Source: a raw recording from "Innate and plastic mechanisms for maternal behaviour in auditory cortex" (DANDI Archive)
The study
Mouse pups away from the nest emit ultrasonic distress calls, and virgin females can learn to retrieve them while co-housed with a mother and litter. The authors imaged excitatory or inhibitory neurons in the auditory cortex of female mice during pure tones, recorded pup calls and calls morphed in tempo, to ask how much call sensitivity is innate and how experience and oxytocin shape it.

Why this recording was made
It is one of many, taken at stages from pup-naive baseline to days after first retrieval. This is mouse NV54 (C57BL/6), a co-housed virgin imaged in vivo 6 days after first retrieving pups. The single grey panel shows two-photon imaging of a calcium indicator (type not recorded) in excitatory neurons; a cell brightens as calcium rises with firing. Pup calls with changed intervals between syllables were played, but sound times are not stored. The clip is an excerpt (raw frames 95-328 of 1620), 232 frames about 0.26 s apart, 0 to 59.14 s. A 3-frame running mean (0.8 s) and light smoothing blur fast events. Contrast is fixed (gamma 0.7); motion and bleaching are uncorrected; scale is not recorded; the picture may be rotated or mirrored. It was not chosen for its content and may be uneventful.

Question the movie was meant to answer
Which excitatory neurons, if any, change in calcium signal while tempo-morphed pup calls are played at this stage, and when?

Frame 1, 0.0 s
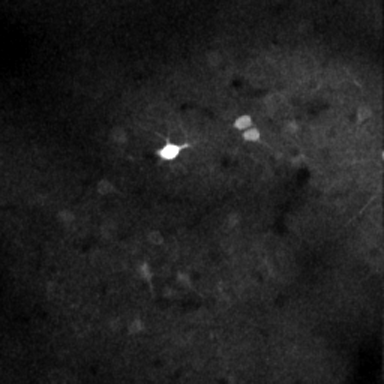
Excitatory neurons in the auditory cortex of a co-housed virgin female are carrying a calcium indicator while she hears pup calls with altered syllable intervals. Spikes open voltage-gated calcium channels, calcium binds the indicator, and the soma brightens, then fades over a second or so as pumps and exchangers clear it. In other work, cortical responses to calls depend on syllable timing, with excitation and inhibition shaping which tempos drive a cell. Six days after first retrieval, the test is whether these neurons answer unusual tempos, and which ones do.

At this moment most labelled neurons look quiet: their somata barely exceed the surrounding neuropil, and several are faint rings, with indicator in the cytoplasm around a darker nucleus. One neuron is intensely bright into its proximal dendrites, and two touching or closely apposed somata are moderately bright and evenly filled, with no dark nucleus. Those three may be firing, but a single frame cannot separate high calcium from heavy indicator expression; in other preparations, nuclear filling often marks overexpression or poor health. The brightest soma is saturated, so further rises there could be hidden. Dark, unlabelled gaps and bands are probably blood vessels or their shadows.

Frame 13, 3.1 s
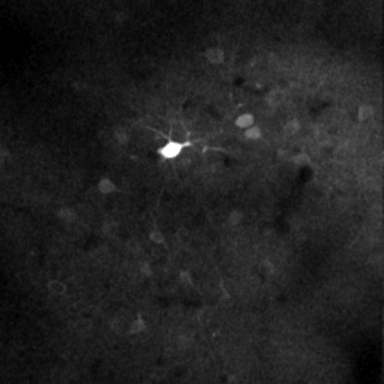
One excitatory neuron, a dim soma below and to one side of the saturated cell, fires, probably in a short burst. Its soma and a proximal process brighten together by 0.5 s, while its neighbours do not rise, so this looks like real calcium entry. The signal peaks near 1.0 s and loses half its rise in about 1.5 s in the soma but 0.8 s in the process, as expected where a thin neurite's high surface-to-volume ratio speeds calcium clearance. Whether a call drove this is unknown.

The paired somata both dim steadily from the first frame, the lower to about half and the upper by over a third by 3.1 s, with their outlines kept. They are probably clearing calcium from firing before the excerpt began. The saturated neuron's dendrites brighten after about 1.5 s, which could mark a burst hidden in its clipped soma. However, the tissue also slips slightly sideways by 1.5 s, and a detached neurite segment and a ring-shaped soma sharpen, so a small depth change may contribute. A soma farther out begins to brighten at 3.1 s, too recently to separate firing from refocusing.

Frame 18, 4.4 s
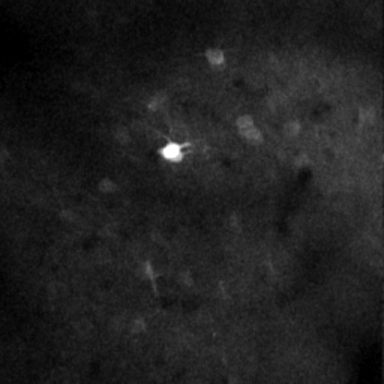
An excitatory neuron well away from the saturated cell very probably fires: its soma starts to climb at 3.1 s and is about eight times brighter, above its surroundings, by 4.1 s. It rises while the tissue holds steady sideways, before the abrupt shift at 4.4 s, and its rim and a fine dendrite brighten with it, as calcium entry predicts. The faint ring-shaped soma and detached neurite fade at the same time, so a small depth change cannot be excluded, and a call response cannot be claimed.

The soma that burst earlier keeps dimming, and so do the paired somata, each on the smooth downward course expected if pumps and exchangers are clearing calcium.

By 4.4 s the brain has shifted abruptly, perhaps as the animal moved: the paired somata seem to merge and the saturated neuron gains a second lobe and parallel proximal dendrites. Averaging across that shift would create these doubled shapes. An elongated cell brightens among the distant cells just as this happens, so firing and entry into the plane cannot yet be separated for it.

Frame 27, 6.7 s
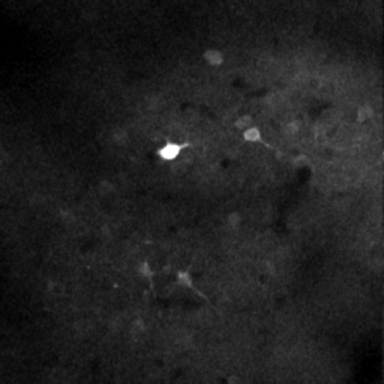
Two excitatory neurons very probably fire together, both starting near 6.4 s. One of the paired somata, the lower, brightens along with a thin process running toward the presumed vessel. A distant neuron, beside the elongated cell seen earlier, brightens with its own long neurite. The saturated cell keeps its outline, most other somata barely change and the tissue is not displaced at that moment, so calcium entry fits better than refocusing. Near-coincident firing could reflect shared input, such as a call, or chance; without sound times neither can be chosen.

The lower paired neuron shows a bright rim around a darker centre as it rises, although it was evenly filled at the start. Cytoplasmic calcium may be leading nuclear calcium, or the plane may cut the cell at a different depth.

Before this, the tissue settled: the doubled shapes resolved by 5.1 s, supporting abrupt movement. The elongated cell peaked at 4.9 s and then faded smoothly, losing about half its rise in under 2 s after the tissue had returned, so it probably fired too.

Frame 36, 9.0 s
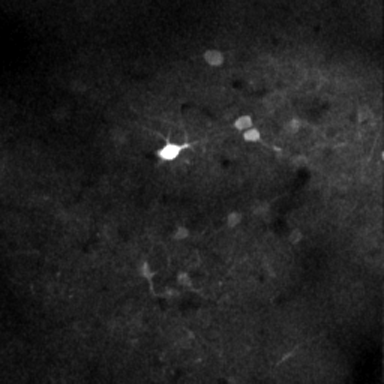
Several excitatory neurons probably fire in turn, with a small drift in depth underneath. The lower paired neuron and the distant neuron, which rose together, peak at 7.2–7.4 s; by 9.0 s the first has lost about a third of its signal and the second about half. The upper paired neuron is still faint at 7.7 s, begins to climb at about 8.2 s and is roughly five times brighter by 9.0 s. A soma in the field below them rises about tenfold between 7.7 and 8.7 s. Each change rises within about a second, and those past their peak fade more slowly, which fits calcium entry followed by clearance better than a plane passing through cells. The upper cell therefore trails its neighbour by nearly two seconds rather than sharing its burst.

The lower cell's rim gives way to even filling as it fades, as if nuclear calcium catches up with the cytoplasm and outlasts it.

The saturated neuron also gains fine dendrites from 7.2 s, and a process appears beside the presumed vessel by 7.4 s. These thin processes could be carrying calcium or coming into focus. No call response can be assigned.

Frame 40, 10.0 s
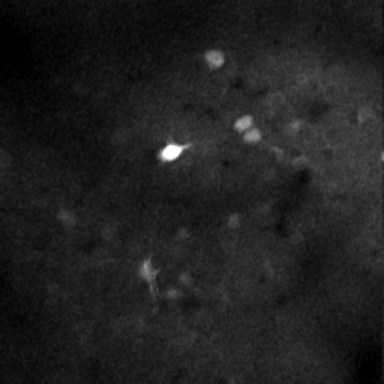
Three excitatory neurons very probably have rising calcium in this second, although the tissue also slips slightly sideways. The isolated soma beyond the pair roughly triples its signal between 8.7 and 9.5 s. The elongated cell among the distant neurons rises more than threefold from before 9.0 s to 9.5 s. The upper paired neuron keeps brightening to 10.0 s, while its lower partner and that cell's process dim, so the two neighbours are moving in opposite directions. A change of focus would not readily brighten one of two touching cells while dimming the other, whereas staggered firing would.

The sideways slip falls at about 9.5–10.0 s, after these rises began, and may explain softer edges. Over the same second the saturated neuron loses most of its fine dendrites while its soma stays clipped, and several dim somata and distant neurites fade. Clearance in thin processes and some loss of focus could both contribute. A soma on the saturated cell's far side from the pair starts to emerge. No call can be assigned.

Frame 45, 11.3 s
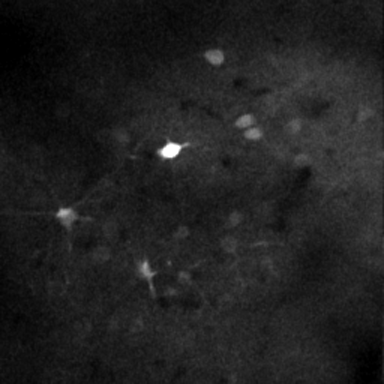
A multipolar neuron to one side of the saturated cell very probably fires. From a faint blur at 10.0 s its soma brightens more than fourfold by 11.3 s, most of it within a second, and several radiating dendrites light up with it from 10.5 s, including a long one running toward the saturated neuron. Soma and dendrites rising together fit calcium entry. Its edges sharpen too, and the tissue shifts back sideways at 10.2–10.5 s, so a small change of focus probably helps reveal the processes.

The elongated cell among the distant neurons rises further to about 10.8 s, probably from another burst on top of the last one, and then begins to fade.

The paired somata both dim now and their process toward the vessel disappears by 11.3 s, soma after dendrite, as calcium clearance would do. The isolated soma beyond them fades by about a fifth and looks evenly filled. No call response can be assigned.

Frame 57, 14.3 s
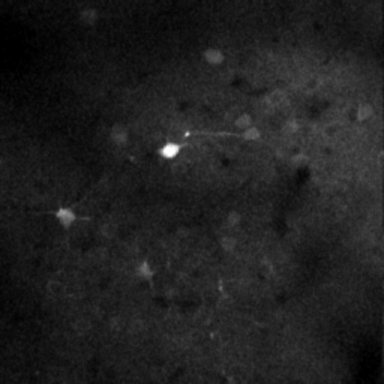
One excitatory neuron in the cluster below the pair very probably fires, likely a brief burst. Between 11.3 and 11.8 s its soma and branching dendrites brighten together around a darker nucleus. The dendrites are almost gone by 12.8 s, and the soma loses half its rise in about a second. The neighbouring soma and the outlines of other cells barely change, so calcium entry followed by clearance fits better than refocusing. A call could have driven it, but so could spontaneous activity.

A thin neurite then lights up from 13.3 s, peaking near 13.8 s, between a bright spot beside the saturated neuron and the lower paired soma. That soma does not brighten with it, so the neurite may belong to a cell outside the plane. Calcium entry is plausible, though a small depth shift could also reveal it. The multipolar neuron dims to about 13.1 s and then brightens again by about a third near 14 s, together with a dendrite, so it probably fires a second time.

The paired and isolated neurons dim gradually while keeping their outlines, as clearance predicts. From about 13 s the saturated soma starts to drop below the clipping level, so its calcium is probably falling too.

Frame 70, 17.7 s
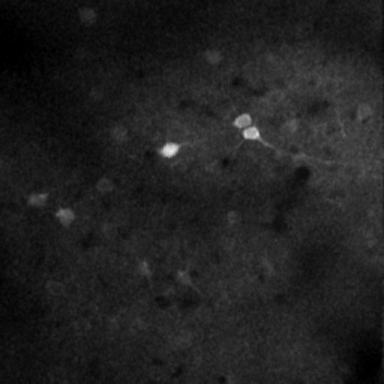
The paired excitatory neurons very probably fire together. They stay faint through 15.9 s, begin to rise by 16.6 s and brighten strongly by 17.2 s. The lower cell continues to 17.7 s, as its process lights up past the presumed vessel and a second, thinner one appears. The distant neuron that rose with the lower cell near 6.4 s brightens with it again, more weakly. Their joint rise may reflect shared input, perhaps a call, about 10 s after the last; this alone cannot show it.

Both paired cells begin with brighter rims around dimmer centres, although they looked evenly filled while dim. Cytoplasmic calcium probably rises ahead of nuclear calcium.

Just before, from about 16.1 s, a soma beside the multipolar neuron brightens roughly eightfold and the ring-shaped cell that burst at 0.5 s rises weakly. The tissue shifts sideways at 16.4–16.6 s, so refocusing may help reveal them, but both then fade slowly, as calcium would. The formerly saturated and isolated somata had been dimming smoothly since before that movement, so clearance explains them better than the shift. The thin neurite nearly vanished by 14.8 s, while its bright spot lingered toward 15.9 s.

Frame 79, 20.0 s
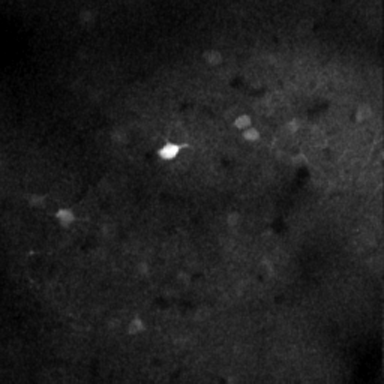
The paired excitatory neurons clear calcium after their joint rise. The lower cell peaks at 17.7 s and the upper about half a second later; both then dim steadily to 20.0 s, while the lower cell's process is largely gone by 18.9 s, ahead of the somata. A thin dendrite should clear faster, and the two outlines stay separate and nearly unchanged, which strengthens the case that they fired. Their bright rims give way to even filling as they dim, so the nucleus probably contains indicator and its calcium lags behind the cytoplasm's; in hippocampal neurons calcium passes freely into the nucleus (PMC1950097).

Another excitatory neuron, triangular and far below the saturated cell, very probably fires briefly: its soma jumps within about half a second, peaks around a darker nucleus near 18.4 s and halves its rise a second later.

The formerly saturated neuron very probably fires as well. Its soma brightens by about half between 18.9 and 19.5 s, regains stubby dendrites at the same time and then declines slowly. The multipolar neuron rises again by 19.2 s too. The tissue is barely displaced then, so drift explains these poorly. No change can be tied to a call.

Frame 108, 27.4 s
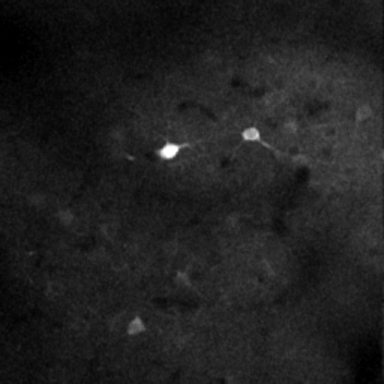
Several excitatory neurons very probably fire at different times. A ring-shaped cell beside the multipolar neuron brightens with a short process by 21.0 s and mostly decays by 22.5 s. The triangular neuron far below the saturated cell rises in two steps, near 22 and 23 s, as a tapering process lights up, and then fades until a small new rise at about 27.4 s. Its shape suggests a pyramidal cell with an apical dendrite. The formerly saturated neuron brightens by about a third near 23 s, with its short dendrites, and again near 25.5 s until it clips, so it too is bursting.

The paired cells dim through 26.1 s. By 27.4 s the lower one brightens sharply, together with two dendrites, while its partner stays faint, so the pair can act separately. The vessel gaps and tissue position hold steady, so calcium entry fits better than refocusing. Its rim returns with this rise, as if the cytoplasm again leads the nucleus.

The distant neuron in the cluster below brightens weakly at the same moment, its third rise alongside the lower paired cell. These joint rises began at about 6.4, 16.6 and 26.6 s, a regular spacing of some 10 s. Repeated shared input, perhaps playback, becomes more likely than chance, though no call can be assigned.

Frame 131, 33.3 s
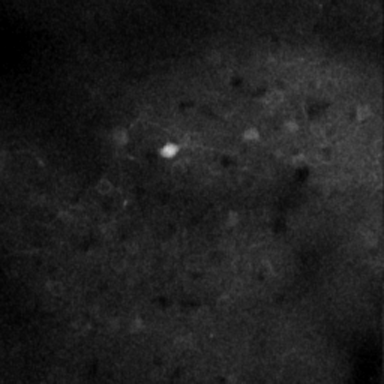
The saturated neuron very probably fires near 28.4 s, then clears calcium over about five seconds. Several of its dendrites and a small spot beside it brighten at 28.4 s, while the nearby somata and vessel gaps hold steady; most of these dendrites are gone by 29.4 s. Its soma, where any rise was hidden, then dims past saturation through 32.3 s with its outline and stubby process kept, to about half its clipped level by 33.3 s. Part of its usual brightness is therefore probably calcium, not only heavy indicator expression.

The lower paired neuron recovers from its burst: its dendrites fade before its soma, which is faint by about 31 s. Its bright rim gives way to even filling by about 29.4 s in a fairly steady plane, as expected if nuclear calcium rises later and clears later than the cytoplasm's. The triangular neuron keeps fading, and the distant neuron that rose with the lower paired cell is nearly gone by 28.4 s.

By 33.3 s the ring-shaped neuron that burst at 0.5 s starts to brighten again at its old place, which could be renewed firing. Fine neurites emerge in scattered places as well, and the tissue had shifted slightly near 32 s, so a small change of depth may contribute. No call can be assigned.

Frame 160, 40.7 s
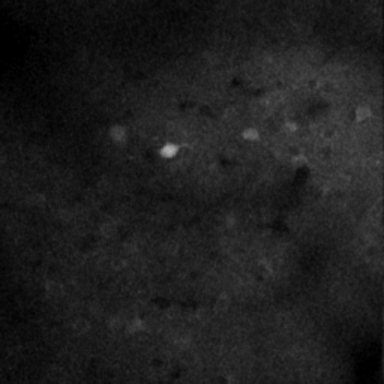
Several excitatory neurons very probably fire in turn, so they are not being driven as one synchronous group. The ring-shaped cell that burst at 0.5 s rises weakly, peaking at 33.8 s. A different soma, just beside the formerly saturated neuron on its far side from the pair and nearer than the multipolar neuron, then brightens about fivefold around a darker nucleus by 34.3–34.6 s, with a faint arching dendrite, and fades through about 38 s. The multipolar neuron itself stays dim. The triangular neuron fires again from about 35.1 s, peaks near 36.4 s and is nearly faint by 40.7 s.

The lower paired neuron dims to 36.9 s, then brightens sharply by 37.9 s with its dendrite toward the presumed vessel, again about 10 s after its last burst and with a barely visible rise in the distant neuron. Its rim returns with this burst and fills in as calcium clears, repeating the 27.4 s sequence while the vessel gaps hold steady. The formerly saturated neuron brightens by about a third in each of two quick steps, near 36.7 and 38.2 s, probably two further bursts. The lower cell's regular spacing favours repeated sounds, but sound times are missing and a slow internal rhythm remains possible.

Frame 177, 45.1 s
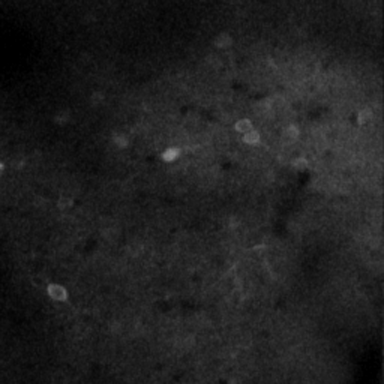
Two excitatory neurons very probably fire in sequence, widening the set of cells that act at separate times. A small cell immediately beside the multipolar neuron brightens around a darker nucleus by 42.2 s, fills in by 43.0 s and then fades. A neuron far below and to the outer side of the saturated cell, previously only a faint outline, then brightens strongly between 43.5 and 44.3 s with several dendrites, one of them long and thin. Its centre stays dark throughout, so its indicator is probably kept out of the nucleus. Its dendrites have mostly faded by 45.1 s while its dimmer soma persists, as expected if thin processes clear calcium faster. Other cells and vessel gaps hold steady through 44.3 s, so refocusing is unlikely.

The lower paired neuron clears calcium until 44.3 s; by 45.1 s both partners appear with bright rims and a fine dendrite. They may be firing together again, but the tissue is displaced more than at any other time and scattered neurites appear, so a depth shift could contribute. No call can be assigned.

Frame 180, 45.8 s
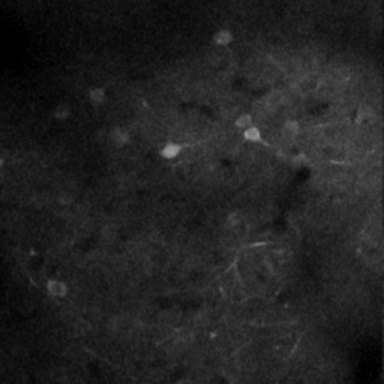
The paired excitatory neurons probably fire together while the tissue moves, then part. The upper cell keeps brightening to about 45.6 s before it fades and loses its clear rim. The lower cell climbs further, to 45.8 s, around a slightly dimmer centre, and its dendrite toward the presumed vessel lights up from about 45.6 s, the same pattern as its earlier bursts. A plane tilting or sliding off one cell and onto the other could add to the split. This rise comes well before the lower cell's next expected burst, so it does not belong to its regular series.

Movement is well supported. The somata shift together, fine neurites sharpen in scattered places, and dim somata emerge on the far side of the field. The branching dendrites below the vessel brighten too, but among so many newly visible neurites, refocusing fits at least as well as a shared calcium rise. The formerly saturated neuron brightens by about a third and regains a process, which is equally ambiguous. The recently active outer neuron dims and becomes two-lobed, so calcium clearance cannot be separated from displacement. No call can be assigned.

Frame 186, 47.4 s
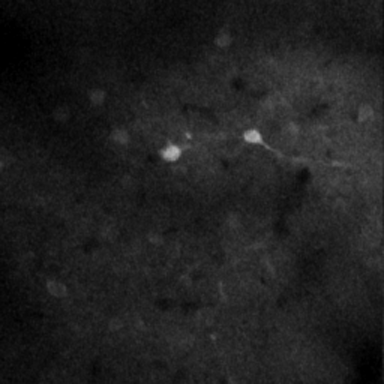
The lower paired excitatory neuron very probably fires again at about 47.1–47.4 s, some 10 s after its burst near 37.4 s and so back in its regular series. Its soma dims slightly from 45.8 to 46.9 s, then brightens quickly together with its dendrite, which now shows past the presumed vessel. Soma and dendrite rising together fit calcium entry, although the tissue is moving again. This time the soma fills almost evenly instead of showing a bright rim, perhaps because calcium from the rise a second earlier was still high in its nucleus; depth could also matter. The distant neuron that usually joins it shows a very weak rise.

The partner fades by 46.6 s and is lost by 47.4 s, while the branching dendrites below the vessel and scattered fine neurites also vanish. Such widespread loss suggests drift as well as calcium clearance.

The thin neurite and bright spot seen near 14 s reappear from 46.6 s beside the formerly saturated neuron, which has brightened steadily. The neurite is clearest at 46.9 s, when the lower paired soma is dim, again suggesting that it belongs to another cell. No call can be assigned.

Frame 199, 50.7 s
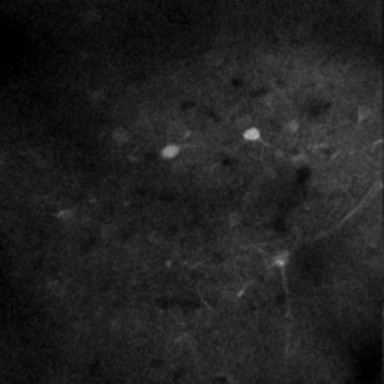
The lower paired excitatory neuron completes another burst and begins to clear calcium. Its soma and dendrite brighten further to 47.9 s, when a second thin process also shows. The dendrite then loses half its rise within about half a second, well ahead of the soma, which has fallen by about a third at 50.7 s. Its partner reappears faintly, peaking near 48.4 s about half a second later, and fades within a second or so. That could be a weak shared calcium rise, but the tissue is settling sideways at 47.9–48.1 s, so refocusing may contribute.

A faint neuron in the field below the formerly saturated cell very probably fires between 48.4 and 49.2 s. It brightens sharply around a dark nucleus, fills in by 49.7 s and is nearly gone by 50.7 s, while its neighbours and the vessel gaps barely change.

By 50.7 s a branching neuron below the vessel appears abruptly, with a bright spot at its soma and long radiating processes. Strong calcium entry could light soma and dendrites together, but unrelated neurites and the multipolar neuron also brighten, some already by 49.7–50.2 s, so a depth shift may contribute. The formerly saturated neuron dims smoothly, as clearance would. No call can be assigned.

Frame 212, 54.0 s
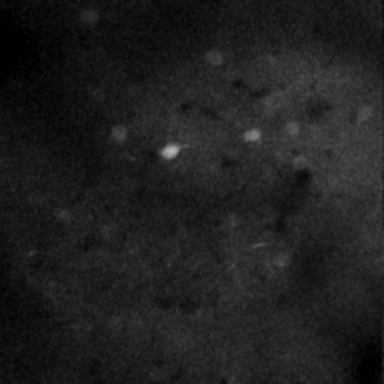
The formerly saturated neuron very probably fires between 50.7 and 51.7 s, then clears calcium slowly. Its soma brightens about twofold over about a second, with its stubby process and faint fine dendrites; most of these fade by 52.2 s, while the soma is still above its starting level at 54.0 s.

The branching neuron below the vessel peaks near 51.2 s. Its long processes are nearly gone by 51.7 s, whereas its soma fades until 54.0 s. That order, with vessel gaps and other somata largely in place, makes firing more likely than I allowed at 50.7 s, though nearby neurites vanish too and drift may contribute.

The isolated soma beyond the pair, active near 4 and 9.5 s, brightens again around a darker nucleus by 51.7 s and then fills in, a third calcium rise that overlaps these two. The lower paired neuron mostly keeps dimming, with only a slight bump near 52.5 s, so it does not clearly join them.

From about 53 s, the soma beside the formerly saturated neuron and another dim round soma rise quickly and begin to fade more slowly. Weak firing is likely, though a short neurite also emerges and drift remains possible. No call can be assigned.

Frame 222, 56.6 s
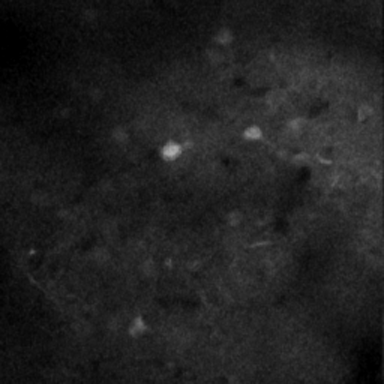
The triangular excitatory neuron far below the formerly saturated cell very probably fires again. Its soma is nearly absent at 55.3 s, bright by 55.8 s, peaks near 56.3 s and is still raised at 56.6 s, while most somata and vessel gaps hold steady through its rise. It has now burst at least four times, at uneven intervals, unlike the lower paired cell.

Before that, the ring-shaped neuron that burst at 0.5 s brightens with its thin process from 54.0 to 55.0 s and then fades over a second or so, and a rounder soma below it rises too. The same cell had risen near 16.6 and 33.8 s, so weak firing is likely, although nearby neurites also appear and vanish on staggered schedules and drift may contribute.

By 56.6 s the tissue has shifted: the formerly saturated neuron broadens after dimming gradually, those neurites disappear, and a curved one emerges near the vessel. The lower paired neuron enlarges and brightens as its dendrite toward the vessel reappears. That resembles its earlier bursts, and one is due at about this time, but the shift makes firing uncertain. No call can be assigned.

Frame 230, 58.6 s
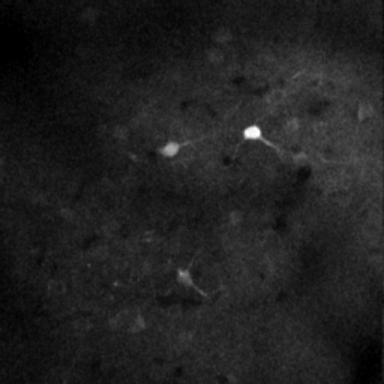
The lower paired excitatory neuron very probably fires a strong burst or several closely spaced ones, the largest of the excerpt. Its soma climbs from 56.6 s, steepens after 57.3 s, shows a brighter rim around 57.6 s and reaches saturation near 58.4 s. Its dendrite toward the presumed vessel brightens alongside, and a second thin process shows by 58.4 s. The soma's outline hardly changes after 57.3 s while its signal keeps rising, so accumulating calcium fits better than refocusing. The steep phase falls about 10 s after its burst near 47.4 s.

The distant neuron with the long neurite, between the formerly saturated cell and the triangular one, fires with it from 57.6 s, soma and processes together. It has risen alongside the lower paired cell repeatedly, so shared input fits better than this cell entering the plane.

The formerly saturated neuron brightens quickly to about 57.1 s and then declines, probably another burst, though its narrowing and lengthening process show that the tissue is also moving. The ring-shaped soma active near 49 s rises weakly by 57.1 s and breaks into fragments by 57.9 s. The triangular neuron fades, mainly as clearance would. No call can be assigned.

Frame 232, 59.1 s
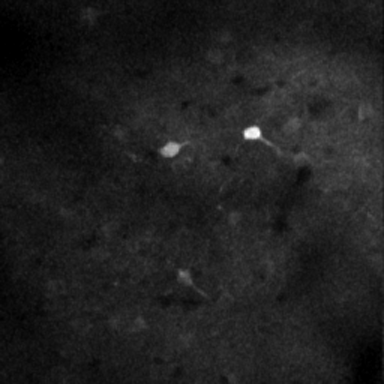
The lower paired excitatory neuron probably stops its strong burst and begins to clear calcium. Its dendrite toward the presumed vessel dims from 58.6 to 59.1 s and its second thin process is nearly lost, yet its soma stays very bright, the same dendrite-first order as after earlier bursts. The distant neuron that fired with it fades by about a quarter over the same half second and loses its upper process, which also fits clearance.

The plane may still be drifting: the formerly saturated neuron's soma broadens as its long process shortens, and a short neurite and bright spot emerge between it and the pair. Loss of focus could therefore help remove the thin processes.

Across the excerpt, many excitatory neurons very probably fired, mostly at separate times. The exception is the lower paired cell and the distant neuron, which rose together about every 10 s from 6.4 to 57.6 s, strongly or weakly. Such regularity is what repeated playback would produce, but without sound times none of these bursts can be tied to a particular tempo-morphed call.

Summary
These auditory cortical excitatory neurons report firing through calcium: spikes admit calcium, the indicator brightens, and clearance dims thin dendrites before somata. Over 59 s many cells very probably burst, mostly at separate times; typical rises take under a second or so and lose half their height in 1–3 s. A ring-shaped cell fired by 0.5 s and rose weakly near 16.6, 33.8 and 55 s. The isolated soma rose near 4, 9.5 and 52 s, the multipolar neuron near 11.3, 14 and 19 s, a cluster cell at 11.8 s and a far outer neuron at 44.3 s. The triangular, probably pyramidal, neuron fired near 18.4, 23, 36.4 and 56.3 s. The initially saturated neuron fired repeatedly, near 19.5, 23, 25.5, 28.4, 36.7, 38.2, 51.7 and 57 s. The lower of two adjacent neurons burst at about 7, 17, 27, 38, 48 and 58 s, with an extra rise near 46 s, and a distant neuron rose with it each time, sometimes faintly. Its adjacent partner peaked near 10 and 18 s. The tissue moved, notably near 4.5, 10, 17, 45, 47 and 57 s, so some fine neurites and dim somata remain ambiguous.

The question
This movie answers it partly. It shows which excitatory neurons change in calcium and when. Most follow no common schedule. The lower paired neuron and the distant neuron are the best candidates for driven cells: the bursts of the first begin near 6.4, 16.6, 26.6, 37.1, 47.2 and 57 s, close to every 10.2 s, and the distant cell's signal changes with it far more closely than expected by chance. This spacing equals 40 recorded frames. Cells at nearly the same point of a 40-frame cycle also occur in this mouse's pup-naive and 24 h recordings and in another mouse's, all during tempo-morphed calls, so the cycle is probably the playback's. Still, sound times are not stored, so which tempo was played at each burst, tempo preference and any effect of experience cannot be read from it.

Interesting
1. The lower paired and distant neurons seem locked to a cycle of about 10.2 s, while their response sizes vary from cycle to cycle, the distant cell's almost tenfold. Different call tempos could cause this, or adaptation and brain state. The tissue moved near the 17, 47 and 57 s bursts but not near 6.4, 26.6 or 37.1 s, so movement is not a sufficient explanation. Confidence is moderate to high for the locking and low for tempo. Test by aligning all 1620 frames, motion-corrected, to the recovered sound list.

2. The adjacent neurons act both together and separately: the upper joins near 17 s, trails by nearly two seconds near 8 s and is silent near 27, 38 and 58 s. They may share some input but differ in tuning or excitability. Confidence is moderate. Test with multi-plane imaging and paired recordings.

3. In the lower paired neuron a bright rim marks most burst onsets and fills in over two to three seconds, whereas the far outer neuron's centre stays dark. The first cell's nucleus probably contains indicator, so its decay mixes nuclear and cytoplasmic calcium; nuclear filling can also mark perturbed cells (PMC9699699). Confidence is moderate. Test with a nucleus-excluded indicator.

